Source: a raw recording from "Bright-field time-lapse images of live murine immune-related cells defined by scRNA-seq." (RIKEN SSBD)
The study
Single live mouse cells were filmed in bright field, then isolated by an automated cell picker and profiled by single-cell RNA sequencing, which gave each cell its type. One set covers three cell lines (T cell, leukemia, hematopoietic progenitor); another covers primary blood CD4+ T, CD8+ T and B cells.

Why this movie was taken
It is one of many recordings in a collection pairing a cell's live appearance with its sequencing-defined type; it was not chosen for any event. This cell was typed as T cell line; the three lines were probably imaged as a mixture (inferred from the file name). Greyscale transmitted light, Nikon Ti2-E, 20x objective, one focal plane, no reporter: brightness is optical contrast and depends on focus. 30 frames, 1 min apart, 0 to 29 min. The field is 32 x 32 µm, enlarged 4x to 0.08 µm per pixel (original 0.32 µm), with fixed contrast and no averaging. The crop appears re-centred on the cell in each frame, so travel across the dish cannot be read, and other objects may shift because the crop moves. Any other cell in view is of unknown type. No treatment is recorded; medium, temperature and substrate are unknown.

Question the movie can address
How do the cell's outline, size, internal texture and immediate surroundings look over 29 min, and do they change?

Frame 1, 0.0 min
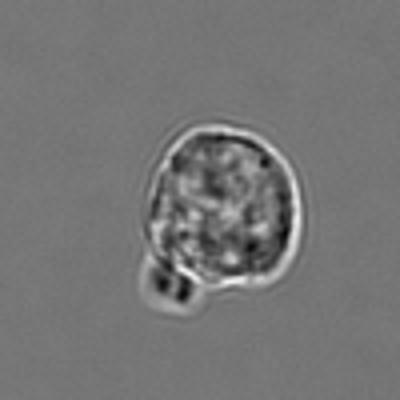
This is a single cultured mouse T-line cell, a free-living lymphoid cell whose plasma membrane is held in shape by a thin actomyosin cortex around a large nucleus and a narrow layer of cytoplasm packed with mitochondria and vesicles. In other work, T cells either stay round, with cortical tension outweighing adhesion, or polarise, pushing out an actin-rich lamellipodium and trailing a uropod (PMC2808253). Here the recording asks which of these, if either, an undisturbed cell of sequencing-defined type shows over 29 min.

At the start the cell is rounded and unpolarised, about 12 by 13 µm, a size that fits a cycling lymphoid line better than a small resting lymphocyte. Its continuous edge suggests an intact membrane, and no lamellipodium or tail is evident. The interior is coarsely granular, probably organelles overlying the nucleus, but no nuclear boundary can be traced without a label.

The cell has two asymmetries, side by side. A body of about 5 µm, smoother and paler with two dense spots, is pressed against its lower flank, where the cell's outline is flattened. It could be a bleb or protrusion of this cell, an apoptotic fragment from another, or adhering debris; whether it keeps its attachment and changes shape should help decide. Just above it the cell's edge is thinner and partly doubled, perhaps a sloping or folded margin of membrane.

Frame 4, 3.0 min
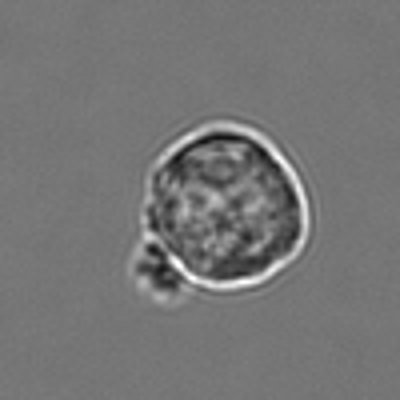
The cortex is mechanically active although the cell does not polarise: its outline is remodelled within single minutes while its diameter stays close to 13 µm. Between the attached body and the lower pole, the flattened edge becomes a shallow, thin-edged bulge at 1 min, reaching out by about half a micrometre. The cell is almost circular at 2 min, and by 3 min it has blunt corners and a slightly ruffled flank above the attached body. Small local shifts in actomyosin tension, with weak blebbing or ruffling, would probably act this fast. No lasting front forms.

The attached body keeps to the same flank but goes from smooth with two dense spots to lobed and granular. Passive, rigid debris is now less likely. A motile protrusion of this cell, perhaps a uropod-like knob holding organelles, fits better, but the cell's sharp edge runs between the two, so a soft adherent fragment that rolls or drifts through focus remains possible. Most interior granules rearrange each minute, through organelle movement or focus. A dark granule beneath the upper opposite flank keeps its place from 0 to 2 min, which argues against large in-plane rotation.

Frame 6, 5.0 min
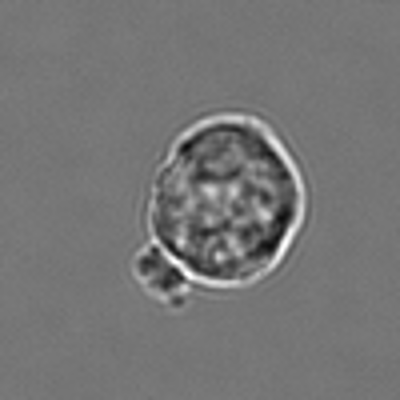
The T-line cell keeps remodelling its cortex without choosing a front. By 4 min its outline is angular, with straight stretches between blunt corners, as if tension were uneven around the rim. By 5 min most corners have softened into an oval of about 12 by 14 µm. The flank above the attached body straightens at 4 min and is then drawn in by a further half micrometre or so, leaving a small notch at its upper end and a thin-edged, faintly convex stretch below. Ruffling was seen here at 3 min, so this may be a locally softer or less tightly anchored cortex, pulled in and let out more readily than the rest.

A rounded structure about 4 µm across stays near the upper pole. Its persistence again argues against large rotation. It could be a vacuole, an organelle cluster or part of the nucleus.

The attached body holds its place but gains a dense knob of about 1 µm at its outer end. The cell's unbroken edge still favours a separate soft fragment, though a narrow connection could lie out of focus.

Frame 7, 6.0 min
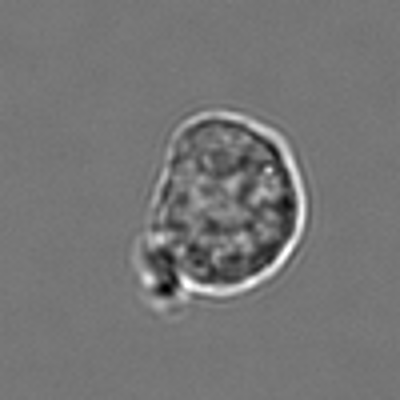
The T-line cell pushes out its upper pole and lengthens slightly, to about 12 by 14.5 µm, giving a lopsided pear shape. The pole and the shoulder next to the weak flank advance by about half a micrometre while the flank itself stays nearly where it was, so the stretch between shoulder and attached body is now straight to faintly concave. A second line runs just inside this edge. A fold or shallow ledge of membrane over cortex that is holding the flank in could produce it, although actin itself is not visible. The opposite side stays smoothly curved, so remodelling remains local, and there is still no clear front.

The attached body becomes more compact and strongly contrasted, and the cell's sharp edge is now interrupted where they meet. That weakens the main evidence for a separate fragment and makes a knob continuous with the cell more plausible. However, the body also looks less sharply focused, so it may simply have tilted or moved over the rim.

The rounded structure near the upper pole is still recognisable, though less distinct, again arguing against large rotation.

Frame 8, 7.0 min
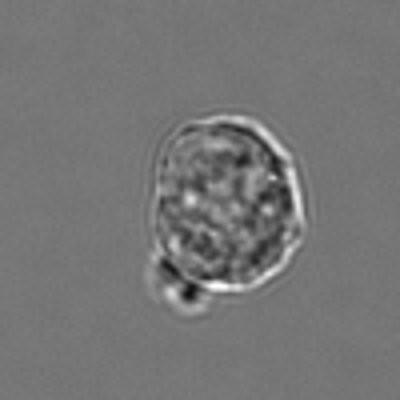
The T-line cell now remodels both flanks at once, so the activity is not confined to one weak patch, as I suggested earlier. The previously smooth opposite side has straight stretches meeting at two corners, with a small blunt projection of about 1 µm at the lower one. This probably reflects locally uneven actomyosin tension plus a small ruffle or bleb. Meanwhile the upper part of the concave flank fills out by roughly 0.7 µm, so that indentation was reversible. Its margin becomes faint and thin, still partly doubled, all the way from the upper pole to the attached body, as a thin ledge of membrane over little cytoplasm would look, though a tilt of that side could also weaken the edge. The cell shortens slightly to about 12 by 14 µm and still forms no lasting front.

The attached body now lies outside a thin but traceable cell edge, with two dense spots along the contact. The gap in the edge at 6 min was therefore probably overlap or focus, and a separate adherent fragment regains ground, though a narrow stalk remains possible.

The rounded structure near the upper pole can no longer be picked out, but a small refractile granule beside the newly angular flank stays nearly in place, arguing against large rotation.

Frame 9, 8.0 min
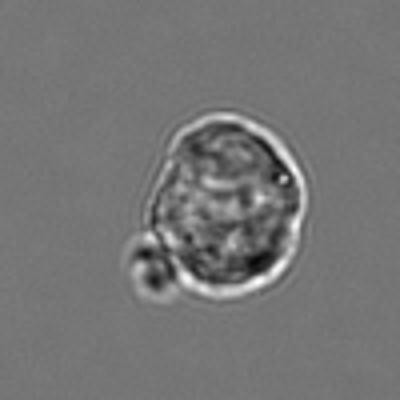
The T-line cell relaxes the angular flank it formed a minute ago. The two corners are rounded off and the small blunt projection has gone, leaving a shallow dent near its former site, so it was a ruffle or bleb lasting about a minute rather than the start of a front. On the other side, the flank leading to the attached body straightens into a slope with a slight notch at its upper end. The cell stays about 12.5 by 14.5 µm, which suggests cortical tension is being redistributed without much change in size.

The attached body rounds up to about 4 µm and sits farther out and about 2 µm along the flank, with a narrower contact. This sliding favours a soft adherent fragment that rolls, but the cell edge is not cleanly traceable at the contact, so a short stalk remains possible.

The refractile granule keeps its place. A curved line now bounds a region near the opposite pole, perhaps the rounded structure seen earlier returning to focus.

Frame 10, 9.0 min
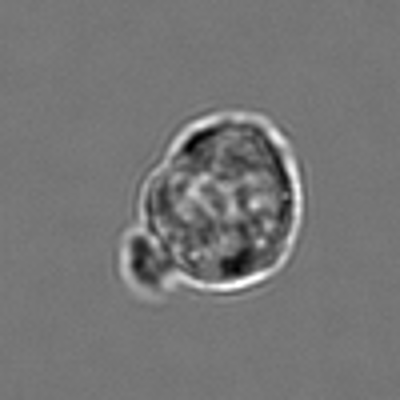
The T-line cell pushes out its weak flank. Between a notch on its upper side and the attached body, the sloping edge of 8 min moves outward by about 0.6 µm and becomes a shallow, thin-edged bulge, with a second line running just inside it. In blebs of other cells, membrane lifts off the cortex under internal pressure (PMC4632591); the inner line could be cortex left behind, or simply a fold or ruffle. The flank was drawn in at 5 min and filled out at 7 min, so it is a repeatedly moving patch, but these changes are too few and too different to call a rhythm. The opposite flank smooths and loses its dent, while the cell stays about 13 by 14.5 µm, without a lasting front.

The attached body changes from round to elongated, about 4.5 by 5.5 µm, and broadens its contact again. Its outward shift at 8 min was therefore not progressive detachment. Its rim merges with the cell edge at the lower end, but fine lines still separate the two, leaving its origin unresolved.

The refractile granule near the flank dims and may have shifted about 1 µm, or partly left focus.

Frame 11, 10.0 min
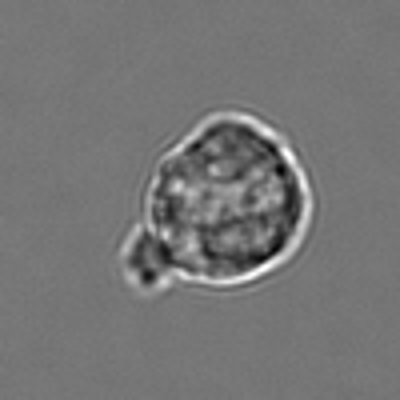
The T-line cell keeps its bulged flank out while smoothing it, again without committing to a front. The notch of 9 min fills and the inner line fades, but the flank itself has not drawn back. A straight slope now runs from a narrower, blunt upper pole to a soft corner, and the flank below it drops steeply to the attached body. Cytoplasm has probably refilled the thin margin, or the side has tilted slightly. The lower part of the opposite flank bows out a little while the cell measures about 13 by 14 µm, so cortical tension is probably being redistributed with little change in size.

The attached body narrows and tapers outward, with one compact dense spot of about 1 µm at its tip, as at 5 min. The cell's edge is interrupted at the contact, where dense material appears to run between the two. A continuous knob therefore gains some support, but a similar gap at 6 min closed within a minute, so overlap remains possible.

A rounded region of about 6 µm appears near the lower flank. A dark granule lies beneath the upper opposite flank, about where the bright one sat at 8 min; it may be the same body on the other side of focus, which makes large in-plane rotation unlikely.

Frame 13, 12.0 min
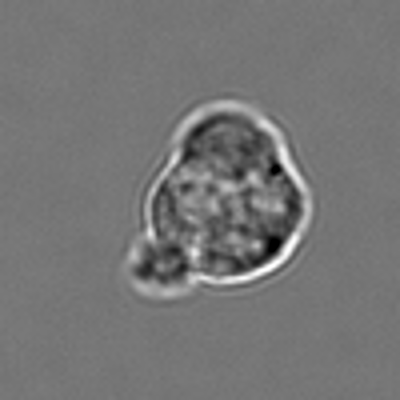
The T-line cell pushes its upper pole out into its largest protrusion so far, a blunt dome with shallow indentations on both sides, while the flank above the attached body draws in slightly. At 11 min the dome holds a pale, granule-poor crescent above a dark line across its base. By 12 min it has widened to about 8 µm, the line has gone and mottled material fills it. This sequence resembles blebs in other cells, where membrane lifts off the cortex and cytosol flows in. Those blebs usually stop expanding within 10 to 30 s (PMC4632591), whereas this dome still grows after a minute, so an actin-driven push or several blebs in succession is also possible. The narrower pole at 10 min was probably its beginning. It has outlasted the earlier one-minute bulges, so polarisation is possible but not established. The cell measures about 13 by 14.5 µm.

A dark granule beneath the upper opposite flank holds its place throughout, so wholesale in-plane rotation remains unlikely.

The attached body blurs, then broadens to about 5 µm with a pale centre, extending farther over the lower flank. The cell edge remains interrupted there, so overlap and continuity still cannot be separated.

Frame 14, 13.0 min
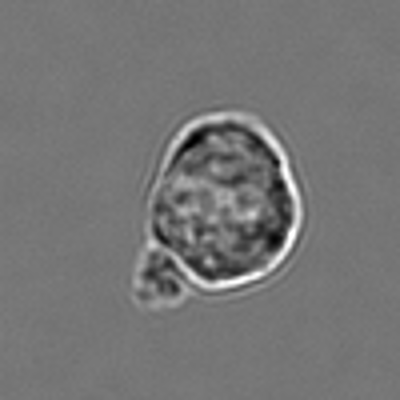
The T-line cell evens out its polar dome instead of developing it into a front. The constriction on the side above the attached body smooths out, the opposite one shrinks to a slight kink, and the cell becomes an egg of about 12 by 14 µm. The dome's waist is lost mainly because the cell body below it narrows by about 1 µm, while the pole itself comes down by only about half a micrometre. The dome is therefore blended into the outline more than pulled back, probably as contractile tension evens out around the cortex. Bleb retraction, which in other cells takes 1 to 2 min as a new cortex forms and contracts (PMC4632591), could account for the small lowering of the pole. Curved dark bands lie beneath the former dome, perhaps folded cortex or displaced organelles. The polarisation I left open at 12 min is now less likely.

A sharp, unbroken cell edge now runs between the cell and the attached body, which is lobed, granular and about 4 by 5 µm. The gap since 10 min was therefore probably overlap, favouring a separate adherent fragment, although their rims still meet at the upper end of the contact.

The dark granule on the lower opposite flank stays nearly in place but fades, so large in-plane rotation remains unlikely.

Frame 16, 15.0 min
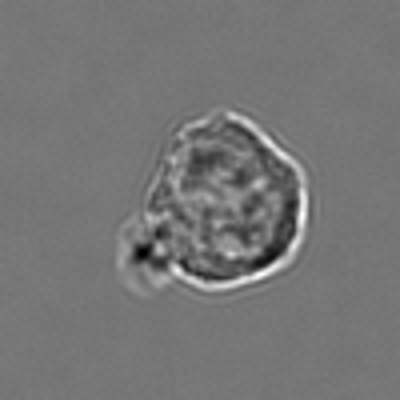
The T-line cell reorganises its weak flank into a thin, scalloped margin, while the rest of its cortex stays smooth. At 14 min it is a rounder egg with only a slight dent in the opposite upper flank. By 15 min a fine outer edge runs from a small notch at the upper pole to the attached body, with a beaded line up to about 2 µm inside it. The outer edge has barely moved, so this looks less like a simple outward bleb than a ruffled or folded margin left as denser cytoplasm draws inward. Several tiny blebs or local tilt could look similar. This flank's repeated activity strengthens the weak-patch idea, but no lasting front is established. The dented flank straightens above a blunt corner, and the cell measures about 13 by 14 µm.

The attached body loses its lobes and blurs around a compact dense spot. The cell edge, still traceable at 14 min, is interrupted at the contact again. Such gaps have closed before, so this one does not show continuity.

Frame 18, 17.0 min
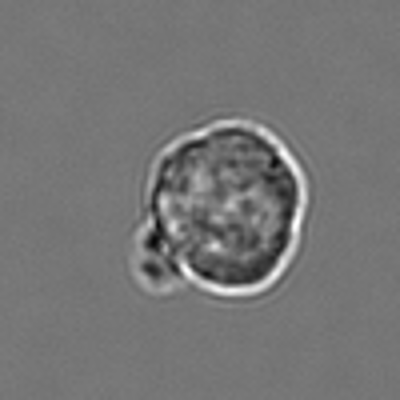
The T-line cell smooths out its scalloped flank within a minute, so the margin at 15 min was a transient ruffled or blebbing state and not the start of a front. By 16 min the beaded inner line is gone, granular cytoplasm reaches the outer edge and the cell is nearly round. The thin margin probably refilled as cortical tension evened out, though cell tilt could also have brought its two lines together.

By 17 min the cell lengthens slightly, to about 12.5 by 14 µm, with a shallow dent beside the upper pole and a faint one on the lower opposite flank. Rounding is therefore brief, and mild remodelling resumes away from the attached body. A dark granule beneath the upper opposite flank holds its place from 16 to 17 min, arguing against large rotation.

The attached body changes from one main dense spot to two lobes, each with its own. A fine cell edge is traceable beside it at 16 min, so the gap at 15 min was probably overlap; contact blurs again at 17 min, and a narrow stalk remains possible.

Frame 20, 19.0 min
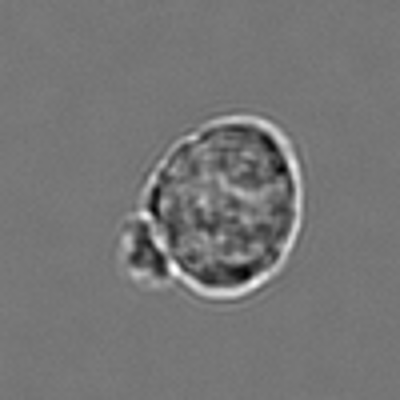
The T-line cell goes through another short cycle of uneven cortical tension and relaxation. At 18 min its outline is angular, with straight slopes beside the upper pole and along the lower opposite flank, and a narrowed lower pole. By 19 min those corners have merged into a smooth, tilted oval of about 12.5 by 14.5 µm. Local actomyosin contraction evening out would probably do this, with little change in size. The flank above the attached body stands out again by its thin edge, from a small notch down to the body. Its outline shifts by less than half a micrometre, so the thin edge marks a persistently different margin here more than a new bulge, and no front forms.

A branched pale line near the cell centre keeps its place from 18 to 19 min. It could be a nuclear fold or a gap between organelles. The granule beneath the upper opposite flank turns bright at 18 min and dark again at 19 min, within about 1 µm, as one body moving through focus would. Both argue against large in-plane rotation.

The attached body changes from a compact, dense lower lobe to a broader granular mass slightly higher on the flank. A nearly continuous cell edge now separates them, so the blurred contact at 17 min was probably overlap and a separate adherent fragment gains support; an out-of-focus stalk is not excluded.

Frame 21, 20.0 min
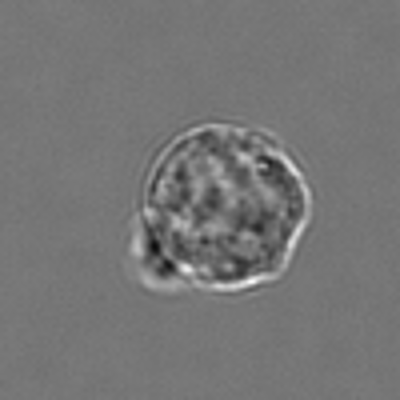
The T-line cell moves its cortical remodelling to the side opposite the attached body while its usually weak flank calms. The notch of 19 min is replaced by a smooth curve. The tilted oval shortens to a rounder cell of about 13 by 13 µm, with little change in projected area. Near the upper opposite flank, a faint outer edge now lies beyond a sharper inner line, perhaps a shallow bleb or membrane fold. The whole rim is fainter than a minute ago, so a focus shift or tilt could also separate the two lines. Below it the flank dents inward above a blunt corner, probably through uneven actomyosin tension. That dent shows that remodelling is not unique to the weak flank, and no front is evident.

The attached body flattens against the cell, with two dense spots along the contact and a pale outer margin. The clear cell edge of 19 min is interrupted again, more likely overlap than new continuity.

The branched pale line is no longer recognisable, which the focus shift could explain. A ring-like granule about 1 µm across lies beneath the doubled edge, close to where the dark granule was at 19 min; it is probably the same body at another focus, so large in-plane rotation remains unlikely.

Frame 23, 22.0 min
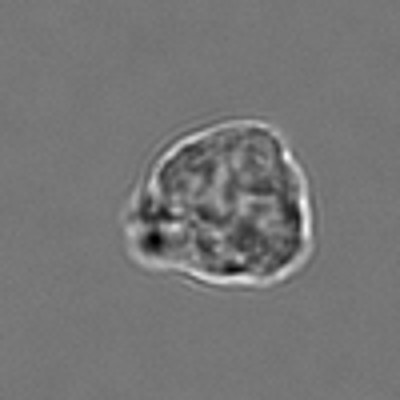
The T-line cell goes from round to angular, with an apparent rim lifting on the way that is probably more optical than mechanical. At 21 min a granule-poor crescent about 1 µm deep runs from the weak flank over the upper pole, between the outer edge and an inner line, while the dent on the opposite flank fills out. The outer edge at the pole has not moved outward, and it has turned from bright to dark, so a tilt or focus shift over a thin cytoplasmic margin explains the crescent better than a wide bleb. By 22 min the crescent is gone: the weak flank is a straight slope, the opposite side has a small kink and a steep edge above a blunt corner, and the cell, excluding the attached body, measures about 13 by 13 µm. Those changes of outline are real, probably through uneven cortical tension.

The attached body goes from two stacked lobes to a broader mass sitting slightly higher, with one dense spot. Its outer rim now runs smoothly into the cell's lower edge, and no cell edge is traceable between them. This is the best support so far for a knob of the cell itself, perhaps uropod-like. But the cell's whole rim is still fainter than before 20 min, and earlier gaps closed within minutes, so overlap remains possible. The ring-like granule cannot be followed securely.

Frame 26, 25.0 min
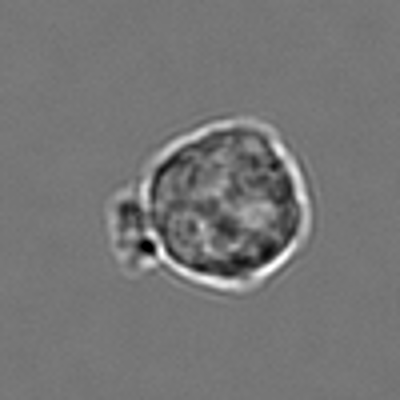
The T-line cell evens out its cortical tension and goes from angular to almost round, about 13 by 13.5 µm at 25 min. The rounding is not direct: by 23 min the cell narrows toward its upper pole, and at 24 min that pole carries a shallow dome with slight dents beside it and a kink on the opposite flank. By 25 min these have largely flattened into blunt corners. The dome probably reflects another brief bleb or ruffle, much weaker than the one at 12 min, and no front forms.

The attached body separates optically from the cell, showing two dense lobes at 23 min and then stretching along the flank to about 4 by 6.5 µm. A sharp cell edge runs along most of the contact at 24 and 25 min, so the smooth join at 22 min was probably overlap. An adherent fragment is again favoured, although the edge dims briefly mid-contact, where a short stalk could remain.

A small granule under the upper opposite flank, ring-like at 23 min and dark afterwards, stays nearly in place, arguing against large rotation.

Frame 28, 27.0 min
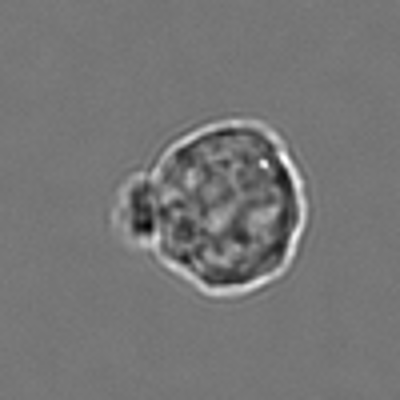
The T-line cell briefly completes its rounding, then moves its cortical remodelling to its lower side. At 26 min most of the outline is smoothly curved, except for a blunt corner on the lower opposite flank and a narrow pale crescent beneath the upper pole, perhaps a shallow membrane fold. By 27 min the edge below the attached body has become a straight to faintly concave slope ending in a new corner, and the opposite flank dents slightly. Uneven actomyosin tension would probably do this; the cell stays about 12.5 to 13 by 14 µm, with no front.

The attached body becomes more compact and shifts about 1.5 µm up the flank. Dense material interrupts the cell edge at 26 min, but a dim line separates them again at 27 min, again favouring overlap and a movable adherent fragment over a fixed knob.

The granule under the upper opposite flank changes from dark to ring-like to bright, staying within about 1 µm if it is the same one. It probably moved through focus, so slight tilt or vertical organelle movement is likelier than large in-plane rotation.

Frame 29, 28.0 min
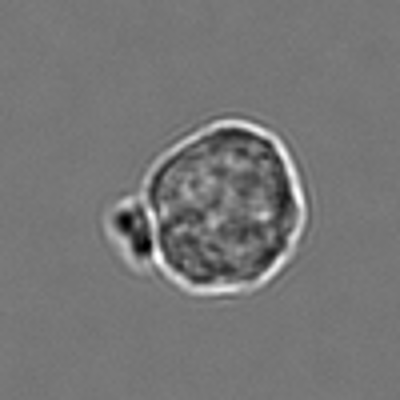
The T-line cell spreads its uneven cortical tension around more of its rim. The concave slope below the attached body fills outward into a gentle curve, while straight stretches form beside the upper pole, on the opposite flank and across a flattened lower pole, joined at blunt corners. The cell stays about 13 by 14 µm, so local actomyosin contraction and relaxation are probably reshaping it without much change in size. The usually weak flank is smooth, with no thin rim or notch, and no front forms.

The attached body slides about 2 µm back down the flank and separates into two dense lobes, one farther out. A sharp, bright cell edge now runs along the whole contact, the clearest boundary so far. With the reversed sliding, this favours a soft adherent fragment, although a stalk outside the focal plane cannot be excluded.

The bright granule is no longer seen at its former site, while the rest of the interior keeps about the same granular contrast. The granule has therefore probably gone through focus or moved; its loss is not a general change in the cytoplasm.

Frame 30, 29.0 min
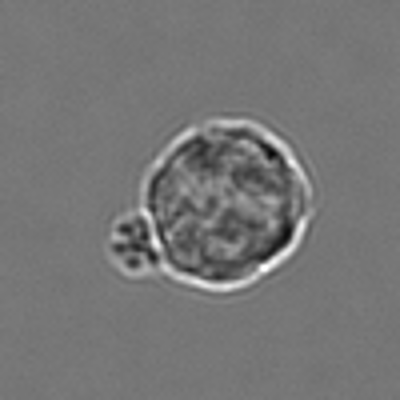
The T-line cell ends the recording by rounding up again, with small local changes at new places on its cortex. The flattened lower pole of 28 min becomes smoothly curved, and the cell measures about 13 by 13.5 µm. Beside the upper pole a small notch interrupts the edge. On the opposite flank, a corner becomes a thin-edged stretch with a second line up to about 1 µm inside it, while the outline there moves out by no more than about 0.2 µm. This is probably a small membrane fold or a very shallow bleb, though tilt could also separate the lines. A thin margin here suggests that the flank above the attached body is at most a preferred site.

The attached body slides about another micrometre down the flank and changes from two dense lobes to a rounded cluster with several dense spots, while a sharp cell edge still runs along most of the contact. A soft, granular adherent fragment remains likeliest, but its origin and any hidden stalk are unresolved.

Over 29 min the cell repeatedly reshapes its cortex within minutes at nearly constant size, without dividing or establishing a lasting front.

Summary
The T-line cell is a rounded lymphoid cell. Its shape probably reflects a balance between internal pressure and a thin contractile actomyosin cortex, which cannot be seen without a label. Over 29 min it repeatedly disturbed and restored that shape. Shallow bulges, corners and dents of a few tenths of a micrometre to about 1 µm came and went within one to a few minutes. The flank above an attached body had a thinner edge than the opposite side almost throughout. It was drawn in (5 min), filled out (7 min), bulged (9 min) and became scalloped (15 min), but other sites changed too (1, 7, 20 and 27 min). The largest protrusion, a blunt polar dome about 8 µm wide, grew by 12 min. By 13 min it had blended into the outline, mainly because the cell body narrowed by about 1 µm. A bleb, an actin-driven push or uneven tension could each explain it. The cell then alternated between angular (18, 22 min) and nearly round (16, 25, 29 min). Its width and length stayed between about 12 and 14.5 µm, with no division or lasting front. The attached body stayed in contact throughout while changing shape, texture and place along the flank.

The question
The movie answers the question partly. Outline and size are answered clearly: the cell is rounded or egg-shaped, its size is nearly constant (mean radius perhaps 4% larger at the end, within what focus could alter), and its outline changes within minutes (compare 0, 8, 13, 22 and 29 min). Texture is answered weakly. The interior stays granular, its contrast ends roughly 13% lower than it began, and its pattern changes, but one focal plane cannot separate organelle movement from tilt or focus (the rim is fainter at 20 to 24 min), and no nucleus can be traced. The surroundings are empty apart from the attached body. A sharp edge separates it from the cell at 13, 28 and 29 min, but not at 22 min, so its identity remains open. Three other T-line cells of the dataset, none with such a body, were also rounded and kept reshaping, two of them more strongly, so this behaviour is not peculiar to this cell. Four cells still cannot define the line.

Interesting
1. The attached body may be a soft fragment, perhaps apoptotic, or the cell's own uropod-like knob. A fragment is favoured, with low to moderate confidence. If it were picked with the cell, foreign RNA could enter the profile. Z-stacks, membrane dye, annexin V and uropod markers would test its origin, and a check for transcripts of the other lines would test contamination.

2. The body ends roughly 3 to 4 µm farther up the flank than it began, after climbing about 6 µm by 27 min and sliding part of the way back. A granule beneath the opposite upper flank, alternately dark and bright, recurs at nearly the same place from 0 to 29 min. If it is one granule, in-plane rotation of the cell is unlikely, and sliding or cortical flow is the better explanation. Surface beads, a nuclear label and faster imaging would separate these.

3. The margin above the body is thin and changeable, perhaps because the cortex there is weaker, the contact disturbs it, or that side slopes. Confidence is low, because a thin edge can be optical and because cells without a body reshape as much or more. Live F-actin and membrane labels, Z-stacks and myosin inhibition would test this.

